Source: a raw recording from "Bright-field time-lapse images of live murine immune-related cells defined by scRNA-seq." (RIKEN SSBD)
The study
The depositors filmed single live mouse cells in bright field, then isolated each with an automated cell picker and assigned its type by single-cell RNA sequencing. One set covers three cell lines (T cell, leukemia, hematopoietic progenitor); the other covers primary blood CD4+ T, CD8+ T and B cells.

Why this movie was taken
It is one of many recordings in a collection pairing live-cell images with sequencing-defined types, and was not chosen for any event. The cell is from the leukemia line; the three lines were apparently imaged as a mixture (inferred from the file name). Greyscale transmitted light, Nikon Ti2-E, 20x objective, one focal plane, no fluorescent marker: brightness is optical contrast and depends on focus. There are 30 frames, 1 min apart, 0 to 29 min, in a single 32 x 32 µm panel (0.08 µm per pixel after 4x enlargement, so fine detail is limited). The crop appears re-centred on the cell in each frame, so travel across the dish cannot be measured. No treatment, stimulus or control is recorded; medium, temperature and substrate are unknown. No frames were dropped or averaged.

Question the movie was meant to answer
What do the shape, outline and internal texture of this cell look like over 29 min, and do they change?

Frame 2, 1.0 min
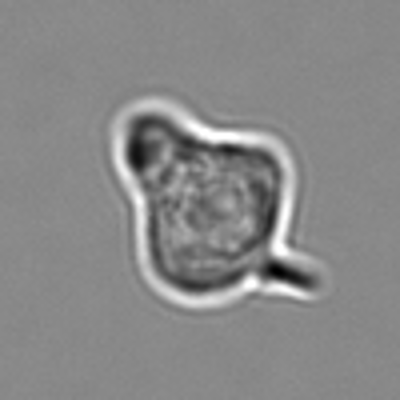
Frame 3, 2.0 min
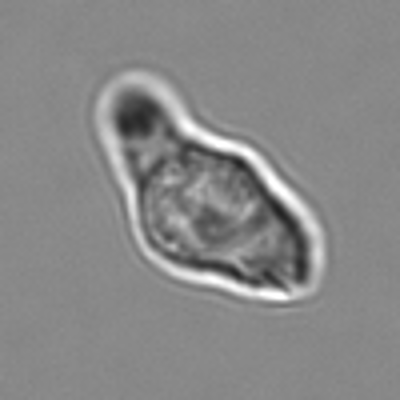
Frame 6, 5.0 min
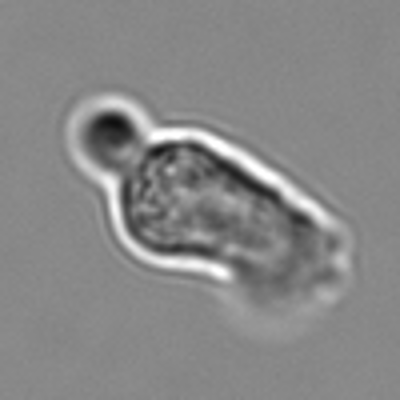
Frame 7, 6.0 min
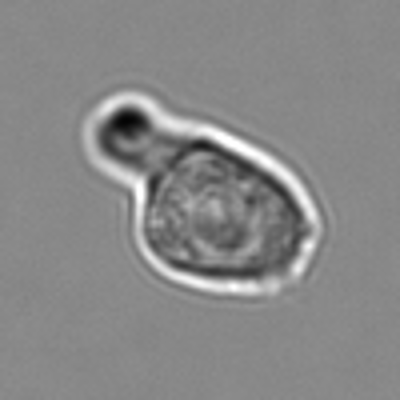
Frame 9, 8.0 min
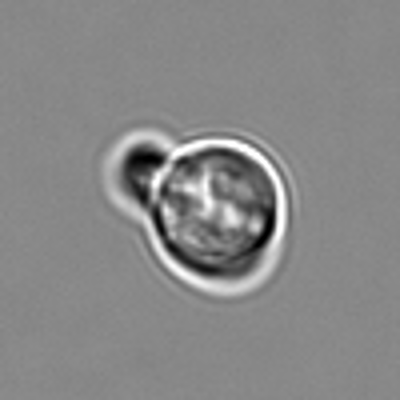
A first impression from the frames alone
Thin remnants of an old front often mark where the next front fills, as if the cell keeps a short spatial memory outside its rounded body. Seen: the stalk at 1 min lies where the filled taper appears at 2 min. The spike at 7 min points to where the veil emerges at 9 min, after full rounding at 8 min. Threads at 17 min lie beside the cap of 18 min. The thread at 20 min is followed by the forked process at 21 min, the thick-based spike at 22 min and the granular front at 23 min. The pointed veil at 25 min lies near the front of 27 min, across the rounding at 26 min. At 20 min the thread sits between two thick lobes, and the later front forms on the thread side rather than where either lobe was. Inference: an adhered retraction fibre may guide or seed re-protrusion, so collapse would not erase the front site. Alternatives: both remnant and new front simply follow a stable polarity axis, or the 21-22 min processes are new filopodia. The notes mention refilling twice but not as a recurring rule.

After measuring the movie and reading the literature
Thin cell spikes do not predict next front
In one crawling mouse leukemia cell thin spikes pointed close to the next broad front in some cases, but across four cells they forecast it no better than chance pairing, so a "memory" held in leftover threads is not shown.

The tests that could prove the mechanism, fibre cutting and adhesion labelling at seconds-scale sampling, cannot be run on these data. The test that could be run, whether a spike predicts the next front, came out against a general rule.

This leukemia cell keeps a dark knob at one end and repeatedly extends and collapses fronts at the other. The first reader saw that thin spikes often point to the next front and proposed that adhered fibres hold a spatial memory outside the rounded body.

The spikes are real: 1, 7, 17, 20-22 and 25 min. The 20-22 min structures sit at nearly one place relative to the knob, so I count five events. Spike and next front differ by 2, 19, 8, 26 and 1 degrees about the body centre, against 17 on shuffling (p=0.08); in the knob-body frame, the proposed test, p=0.32. The spike beats a leave-one-out mean direction in 4 of 5 pairs, and 5 of 8 automated events. This cell alone therefore leans towards the claim, but the pairs were picked by eye and are few.

Not all are shown to be remnants. Two of five tips (1 and 25 min) lie 2.5-4.1 um outside the preceding outline; three of five could be leftovers. Travel across the dish is unknown. No fibre is visible beyond the rounded cell at 8 min; 26 min is undecided.

All three other leukemia cells make spikes; one T cell and one progenitor cell lack such long processes. In none of the three did spike direction significantly predict the next front. Pooled over four cells the difference was 49.5 versus 52.2 degrees shuffled (p=0.22, N=70), while a synthetic 15-degree guide was readily detected. The spike was closer than the leave-one-out mean in only 28 of 70 events, 23 of 62 outside this movie.

Some results point the other way. One overlap test was positive in one movie at lag +1, though also at lag -2. Fronts persisted slightly better from spike-bearing frames in four of four cells (about 10 degrees, p=0.08-0.15). The detector misses the faintest threads.

The best reading is ordinary: spikes and fronts share a semi-stable front sector, and the 20-22 min process may be the next protrusion beginning. The cause is inferred. The nearest opened paper, PMC7877599, describes polarity and pseudopod-position memory in amoeboid cells; fibre-guided respreading is known after mitosis (PMC7614879). Nothing new is established. The record says nothing on this and no source paper was found.

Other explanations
1. Some spikes are early stages of the next protrusion, not leftovers (about 50% for at least one, e.g. 20-22 min; compatible with the best explanation). For: thread, fork, thick-based spike, then long front at 23 min, at a nearly fixed place relative to the knob; 2 of 5 tips lay outside the preceding outline. Against: the 23 min front points 19-26 deg away in the body frame; the 20 min thread lies within 0.8 um of the 18 min edge.

2. Adhered retraction fibres guide or seed re-protrusion (about 7%). For: 4 of 5 hand pairs closer than the leave-one-out mean; 1->2, 17->18, 25->27 within 8 deg; spike-frame persistence trend (p about 0.1); plate9_57 lag +1 overlap; known after mitosis. Against: null in pooled direction test; 23 of 62 in the other cells; 7->9 misses by 19 deg and 20->23 by 26 deg; no fibre visible at 8 min; 26 min undecided; no adhesion marker.

3. Short-term intracellular positional memory (about 10%). For: front direction persists about 1 min; spike-frame trend. Against: previous front predicts next front poorly over the five events (31.8 deg); 1 min sampling cannot separate it from polarity.

4. Hindsight selection (likely contributes). Pairs were chosen with 1-3 min lags; agreement is weaker with fixed-lag automated pairing, though that detector also misses the faintest threads.

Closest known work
Nearest: PMC7877599 (passages opened): amoeboid cells have a ~20 s memory of last pseudopod position and a ~2 min polarity-axis memory (Dictyostelium; similar memory in neutrophils and others). Same: fronts recur in a semi-stable front sector. Differs: memory is intracellular, not in threads; other cells; finer timing. Left as new: nothing established; only the untested thread-guidance idea in interphase-like leukemia cells.

PMC7614879 (passages opened): retraction fibres give mitotic cells a memory of interphase shape and daughters respread along them. Same: proposed mechanism. Differs: MCF10A division, fibres demonstrated.

PMC8257581 (passages opened): MDCK cells leave long-lived footprints that steer later migration. Same: external spatial memory. Differs: much longer times, micropatterned tracks.

PMC4167701 (abstract only): filopodia adhesions mature with local lamellipodium cycles. Same: thin process and sheet share a site. Differs: spreading fibroblasts.

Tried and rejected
First detector (opening radius 22 px) missed the stalk at 1 min and spikes at 7 and 22 min, so its main-movie result has no weight; replaced by radii 26 and 32, which still miss 17, 20 and 25 min. The in-sample cell-mean predictor was partly circular and was redone leave-one-out; the pooled conclusion held. Contrast at the remnant site in the knob frame (2 grey levels at 8 and 26 min) was too narrow to exclude a bridging fibre; the wider sector test leaves 26 min undecided. Dots rejected as a position reference. Automated front direction fails at 13 min (inscribed circle sits in the front); removed from the lag statistics in a check but not in checks. Knob/uropod exclusion sectors were set by hand. Other movies' spikes were not hand-paired.

